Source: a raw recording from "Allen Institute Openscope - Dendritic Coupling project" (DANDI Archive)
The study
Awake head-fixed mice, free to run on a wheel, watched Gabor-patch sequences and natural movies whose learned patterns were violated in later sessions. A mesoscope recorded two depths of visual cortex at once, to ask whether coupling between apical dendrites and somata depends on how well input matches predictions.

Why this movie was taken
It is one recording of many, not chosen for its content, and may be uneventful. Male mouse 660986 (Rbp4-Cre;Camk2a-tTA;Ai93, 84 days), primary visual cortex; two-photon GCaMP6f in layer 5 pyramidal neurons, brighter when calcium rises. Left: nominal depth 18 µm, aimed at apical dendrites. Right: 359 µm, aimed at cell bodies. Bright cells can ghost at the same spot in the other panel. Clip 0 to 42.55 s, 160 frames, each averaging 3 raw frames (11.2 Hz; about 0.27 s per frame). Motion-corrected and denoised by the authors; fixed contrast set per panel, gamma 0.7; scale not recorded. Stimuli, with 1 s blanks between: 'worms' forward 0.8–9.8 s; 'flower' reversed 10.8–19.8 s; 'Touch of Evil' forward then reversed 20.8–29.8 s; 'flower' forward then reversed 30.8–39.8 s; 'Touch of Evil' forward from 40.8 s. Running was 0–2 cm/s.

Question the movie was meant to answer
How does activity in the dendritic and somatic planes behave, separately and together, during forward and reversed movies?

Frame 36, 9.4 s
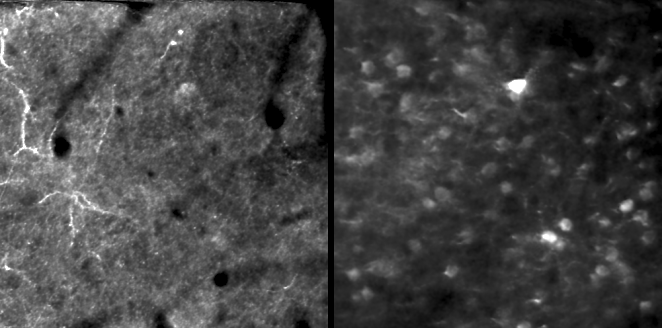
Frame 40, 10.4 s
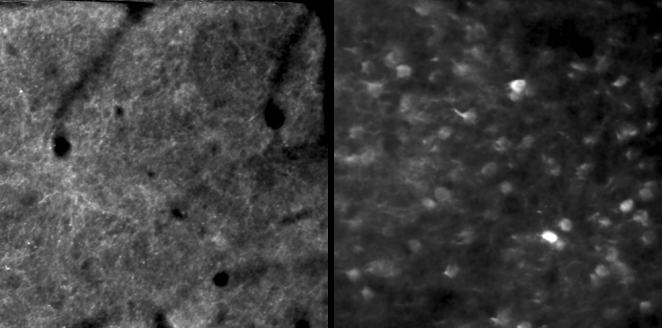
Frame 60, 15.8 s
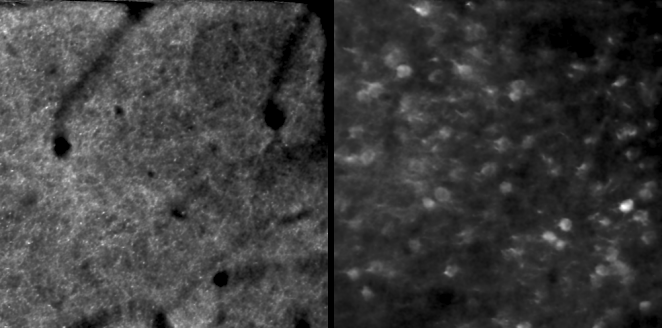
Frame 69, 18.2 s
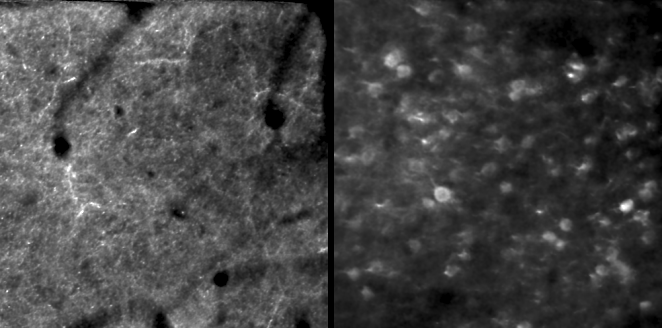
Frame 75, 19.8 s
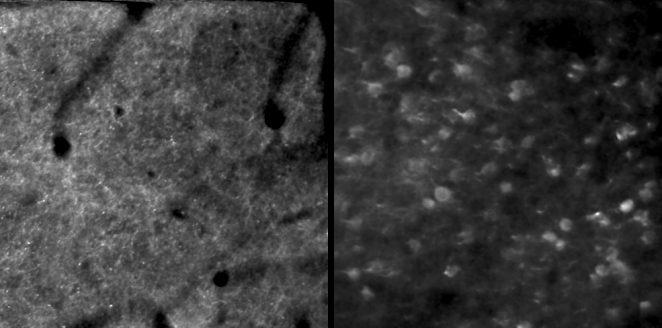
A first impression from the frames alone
A two-step ensemble sequence repeats under two different movies. Seen: at 9.4 s the forked edge dendrite is lit with one bursting soma of the pair, and by 9.6 s a long branch running alongside the vessel lights while the deep cluster is bright. At 24.1 s the same soma and edge dendrites light first, and at 24.4 s what appears to be the same long branch lights with the same deep cluster. The notes record the fork-and-soma repeat. They do not record that the following branch-and-cluster step also repeats in the same order. In the first case the cluster was already bright at 9.4 s, so the order is clearer for the branches than for the somata. Inference: layer 5 may contain an intrinsic ensemble order that can be triggered under different images, or by an arousal change.

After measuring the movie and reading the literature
Repeated brain-cell sequence has two different second steps
One nerve cell and a set of surface branches light up together twice, but the branches and the deep cell that follow are different ones each time, so the claimed two-step sequence does not repeat in this movie.

Missing first: the deciding test, session-long order against shuffled times, cannot be run on 43 s clips. There are two fork events, so an order preference cannot be excluded statistically. What can be tested is whether the two second steps are the same, and they are not.

First step, seen. A fork and an edge dendrite in layer 1 brighten with one soma of the close pair in 2 of 2 fork events, f35-38 and f90-91. Pattern correlation is 0.77 and 0.75, and 0.95 for the soma.

Second step, seen. The 'same long branch' is two dendrites 7 to 14 pixels apart sharing 1% of their area, against 55-81% for successive frames of one event. Left-panel drift is at most 0.1 pixel. The 'same deep cluster' is two touching or overlapping cells, and the brighter one switches. So 0 of 1 possible repeats.

Order, seen. The dendrite and soma that followed at f92 had fired together at f25, before any fork onset. A small sub-threshold bump in the fork area at f21-24 accompanied the other cell of the pair. The pair soma fired at f83 without a second step. Both of the first reader's refutation conditions are met.

Against this reading. By threshold, the left-cluster site follows the pair soma in 2 of 3 onsets (p=0.01, uncorrected); one is probably spill from its saturated neighbour. On day 80 it follows in 1 of 2, inside a broad event, and on day 91 in 0 of 2. The dendrite-soma pairings also have exceptions: the left site fires without branch B at f143 and three times on day 80, and the pair soma without the fork at f83 and on day 91. On day 80 the fork match is sub-threshold.

Could processing make it? Averaging three frames (0.27 s) blurs which compartment starts first, denoising could smooth weak signals, and the 43 s excerpt limits counts. Shrinking does not create branches 7-14 pixels apart. Crosstalk makes the round left-panel ghosts; some bleed at branch B is not excluded.

Biology. The recurring pairings resemble single neurons with tuft-wide events, known in V1 layer 5, including somatic events that fade before the tuft (PMC6974354). Identity is inferred and the cause of timing is untested. Repeating ensembles and sequences are reported in layer 2/3 (PMC8376248). No paper on this dataset was found. Nothing is left as new: neighbouring dendrites and adjacent cells were taken for the same ones.

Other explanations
1. Intrinsic ensemble order triggered by different images (first reader). Against: step 2 changes dendrites and soma; the f92 set fires first at f25. For: pair soma then left-cluster site 2 of 3, p=0.01 uncorrected, one probably spill. About 4%.
2. Same branch displaced by motion or depth change. Against: fork superimposes, left shift 0.1 px or less, best-shift IoU 0.21; and branch B fires at f26 on the B track. About 1%.
3. Shared arousal or drive opening a window in which many cells fire. Compatible and can coexist: dense left-side frames at f21-28 and f34-38 (up to 86 per thousand pixels). No pupil data; running 0-2 cm/s. Untested.
4. Crosstalk. Round left-panel spots at the pair and cluster are ghosts. For the dendrite masks the right panel at the same spot correlates weakly for fork and A (0.25, 0.20) but 0.55 for B, amplitude 0.074 v 0.30 on the left, so some bleed or a nearby right-panel process at B is not excluded. It cannot make thin branches that are brighter on the left. Under 3%.

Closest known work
PMC6974354 (opened, passages), nearest: V1 layer 5 tuft branches of one neuron correlate at r=0.92, 98.6% of tuft events pair with somatic ones, about 40% of somatic events fade before the tuft. Same: fork with pair soma, and a smaller somatic event (f83) without tuft signal. Differs: neurons there were sparse and traced; here identity is inferred.
PMC8376248 (opened, passages): layer 2/3 V1 ensembles and seqNMF sequences persist across days. Same idea as the claim; other layer, long data, surrogate tests for coactivity.
PMC10860604 (opened), PMC10192216 (opened): related OpenScope work, no match in passages read.
PMC3689151 (title and opening only): repeating spike sequences in hippocampal CA3 slices.
Left as new: nothing.

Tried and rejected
Drift between events. Free translation of the branch mask. Template matching of fork, A and B maps on every frame of three clips: it recovers each defining event but ranks f92-93 outside A's top 8 frames. It ranks only f25 from the f25-28 B event (r 0.44), because other dendrites were lit then; the B overlay and trace show that event. Circular shifts of onsets: weak, 1-3 onsets each, seven pairs, uncorrected, ROIs drawn from the same events, and smooth traces. Cannot be run here: session-wide shuffle, grey-period test, trunk tracing, pupil.

